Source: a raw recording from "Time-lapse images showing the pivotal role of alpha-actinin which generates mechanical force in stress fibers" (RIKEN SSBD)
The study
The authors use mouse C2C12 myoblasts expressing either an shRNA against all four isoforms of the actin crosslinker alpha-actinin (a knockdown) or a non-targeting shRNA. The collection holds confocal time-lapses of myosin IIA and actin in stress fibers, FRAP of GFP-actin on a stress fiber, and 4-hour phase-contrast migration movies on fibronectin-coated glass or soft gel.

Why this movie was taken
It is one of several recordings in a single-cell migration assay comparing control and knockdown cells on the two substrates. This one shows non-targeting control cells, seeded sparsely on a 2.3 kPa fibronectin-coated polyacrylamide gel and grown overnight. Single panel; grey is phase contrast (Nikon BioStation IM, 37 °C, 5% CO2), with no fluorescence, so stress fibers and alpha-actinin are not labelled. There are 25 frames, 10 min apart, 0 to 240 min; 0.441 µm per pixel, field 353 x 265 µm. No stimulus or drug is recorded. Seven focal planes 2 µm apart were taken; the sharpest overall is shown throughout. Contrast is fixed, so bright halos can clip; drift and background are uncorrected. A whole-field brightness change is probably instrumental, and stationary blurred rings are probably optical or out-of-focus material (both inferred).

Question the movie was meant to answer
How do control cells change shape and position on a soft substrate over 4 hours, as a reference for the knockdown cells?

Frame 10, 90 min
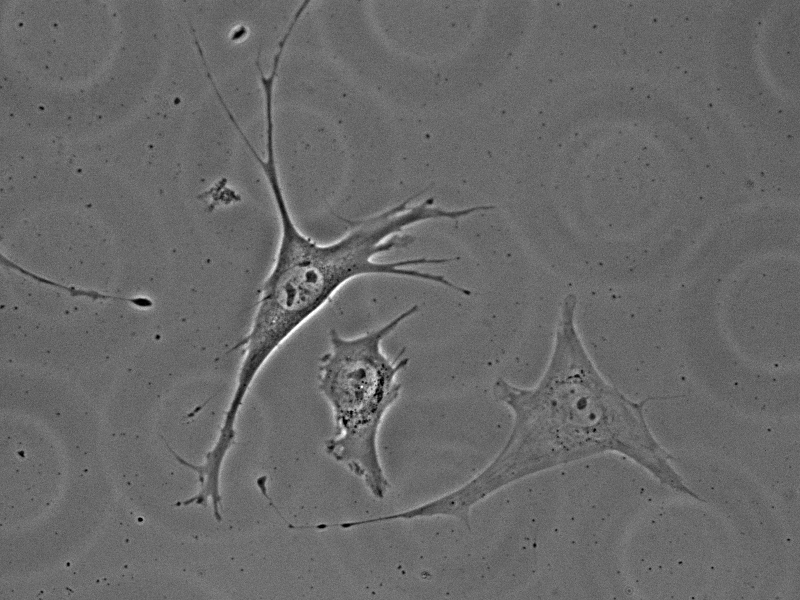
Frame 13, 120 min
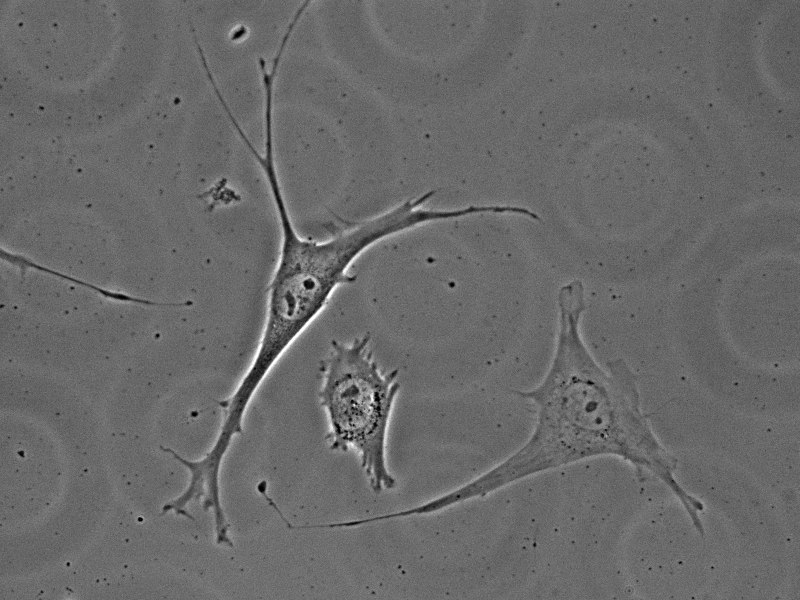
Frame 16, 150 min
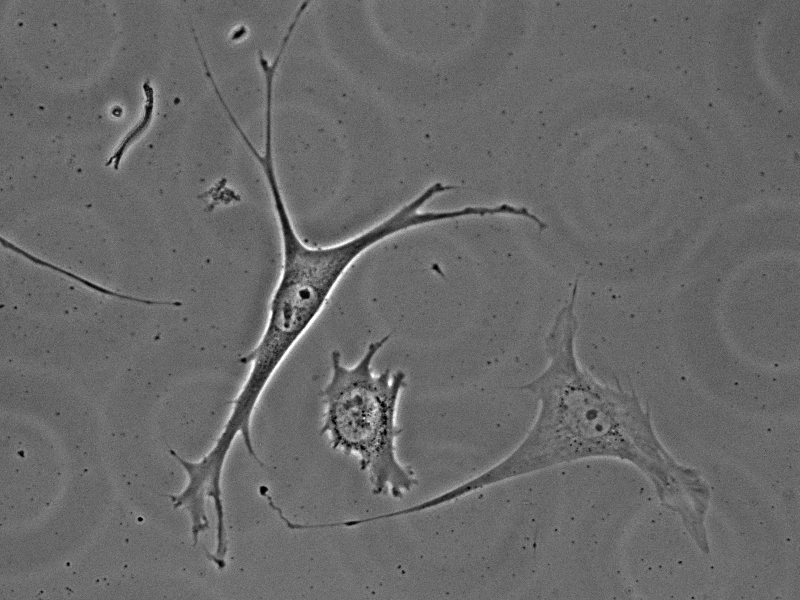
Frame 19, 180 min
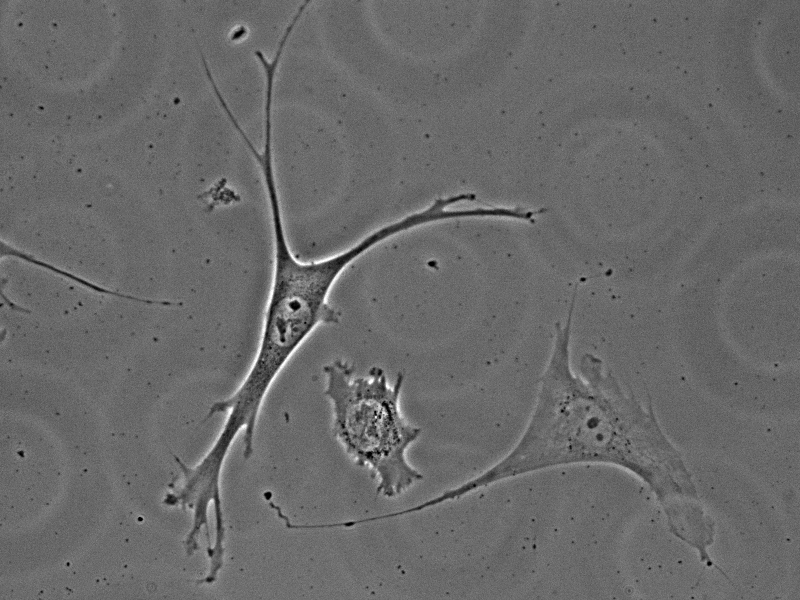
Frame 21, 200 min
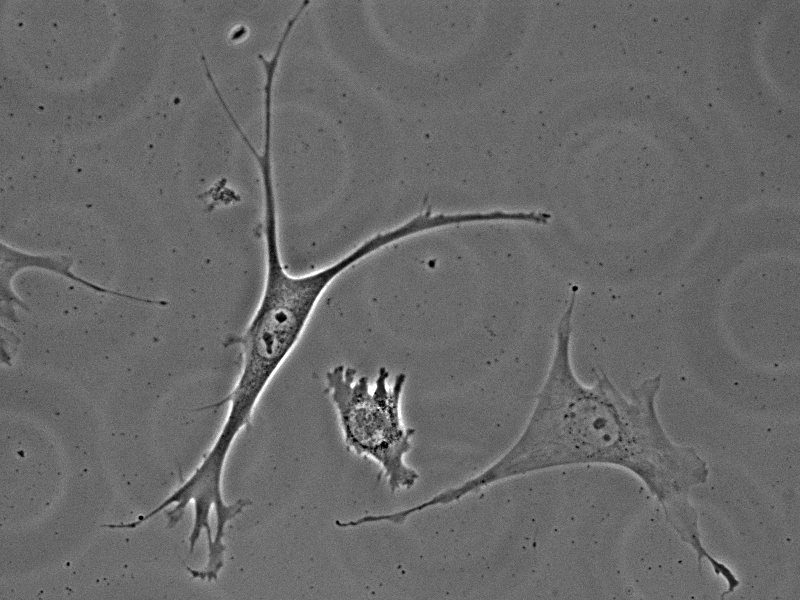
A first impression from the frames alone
Two abandoned prong tips pull together along a strand, seemingly without slowing, and merge. Frames: the prong threads are gone by 110 min but both tips stay on the gel. The gap closes modestly over 110-130 min, mostly between 130 and 150 min, and a single body then persists. The lower tip does most of the moving. Inference: an elastic strand or relaxing gel should move fastest just after release. A late closure fits gradual adhesion failure on one side, or contractile material in a cell-free fragment, better than simple recoil. The 10 min interval and by-eye positions make the time course uncertain.

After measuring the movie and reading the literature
Two stranded cell tips draw together and merge
When one muscle precursor cell pulled in a forked arm, the two small lumps left on the gel drew together, became one body about 40 minutes later, and that body was then drawn into the cell's arm.

The tests that would settle the cause (labels, blebbistatin, gel beads, faster imaging) cannot be run on this record, so only the motion is established.

As this control myoblast withdrew a forked side arm, its two lower prongs thinned to threads sharing one apex (100 min). Ten minutes later dark bodies lay on the gel: one from the upper prong, two touching beads from the lower. Both had already pulled back by several micrometres, so a fast first recoil could have been missed.

The approach is real, in one event. The gap fell from about 16.7 um at 110 min to 14.2, 11.7 and 6.5 um, with one body at 150 min. The lower body moved about 8 um and the upper about 3 um by 140 min. Good specks 10-17 um away mostly stayed within 0.4 px, so neither gel nor stage carried them. Each frame is a single focal plane, which might hide a thread or stack two bodies but could not make this approach. Darkness fell about 16% on merging, so true membrane fusion is not shown.

The first reader's reasoning is partly supported. Late closure argues against a simple spring, but a membrane tether pulls with nearly constant force and would not slow either. Whether the remnant is cell-free is open. Faint lines toward the parent pass a loose test in 8 of 10 frames, a corrected one in only 2 of 10, and fail at 140 and 180 min. The strand between the bodies is clear at 140 min, weaker at 130 and undetected at 120. At 140 min, after the fast step, no parent thread is detected and the upper body has moved away from the parent's side, so the parent did not obviously do the pulling. At 210 min a strong thread joins the body to the arm, which draws it in by 230 min.

Across the data, 2 of 2 pairs with a visible strand between them merged, both in this movie. One pair with no visible strand stayed about 10 um apart for 170 min, despite a brief parent thread; another was watched for one interval only. None of 5 other movies shows the full sequence. In one knockdown movie, a fragment without a visible thread kept remodelling and was retaken, which favours contraction.

Tension along the strand is the best reading, about 55%; contraction about 30%. The source paper was not found. Puncta that coalesce along retraction fibres are already known (PMC9950420). What remains is a modest variant: two prong tips merging and being taken back.

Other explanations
1. Actomyosin contraction within the remnants, about 30%. For: no slowing; fragments in 0207_15 remodel for over 60 min with no visible thread. Against: passive tension predicts the same motion; the unstrung pair in 0207_6 shows no such activity. No label, no drug.
2. Spring-like recoil with gradual peeling of the lower tip, about 10%. For: the lower body moves most; the second pair is almost still, then closes within one interval. Against: the pace rises as the gap shortens, but adhesion loss could hide slowing and a fast phase at 100-110 min was not sampled.
3. Passive gel relaxation, under 2%: good specks mostly move under 0.4 px while the bodies move 6-18 px. One speck moved 1.2 px, still far less.
4. Debris, drift, focus-plane choice or display, about 2%: the pieces arise from the prongs and are followed frame to frame.
5. Chance encounter, about 1-2%.

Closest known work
Nearest opened: PMC9950420 (passages). Small puncta move along retraction fibres and coalesce into swellings that become migrasomes. Same: bodies on a retraction fibre move along it and merge. Differs: puncta on fibres imaged by fluorescence, not the um-scale ends of two prongs closing over about 15 um and then drawn into the cell. What is left as new is only that variant, in two events in one movie.
PMC7617726 (passages): three-way junctions of retraction fibres, and broken fibres that pearl like beads on a string. Same: likely geometry and beading. Differs: no merger of two stranded tips or recapture in the passages read.
PMC11347286 (passages): cut stress fibres retract fast then slow. Differs: intracellular fibres.
PMC7842913 and PMC4063953 (abstracts only): rear-retraction failure with cell fragmentation under a bacterial effector. PMC12540046 (opening only): motile large vesicles, blebbisomes. Not opened.
Membrane-tether coalescence is recalled from memory; a check did not find it. A lead only.

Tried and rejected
Tests needed and not possible here: labels, blebbistatin, gel beads, faster imaging.
Parent thread: of 10 frames from 110 to 200 min, 8 have a leftward line at p below 0.05 (110, 120, 130, 150, 160, 170, 190, 200), but the lines were placed after looking at a check and only 2 of 10 (120 and 160 min) survive correction for the 18 lines tested. It fails at 140 (p 0.45) and 180 (p 0.34 and 0.28), and the far segment at 170 fails (p 0.075). A continuous thread is therefore not shown before 210 min (0 of 400).
Controls of the method: a check recovers the visible 100-min thread (0 of 400). Earlier nulls in checks were contaminated by halos or cells and dropped; a check gave weaker p values. In a check the bright halos gave no dark strand at 110-120 min.
Display and processing: each frame is one of seven focal planes, not a projection or average. Plane choice could hide a thread and bodies could overlap in depth, so fusion is unproven, but it could not create a steady lateral approach of 10 um. Fixed contrast can clip dark or bright values and affects the darkness totals.
Genotype comparison rejected: too few events. The last arithmetic script was refused for lack of calls.

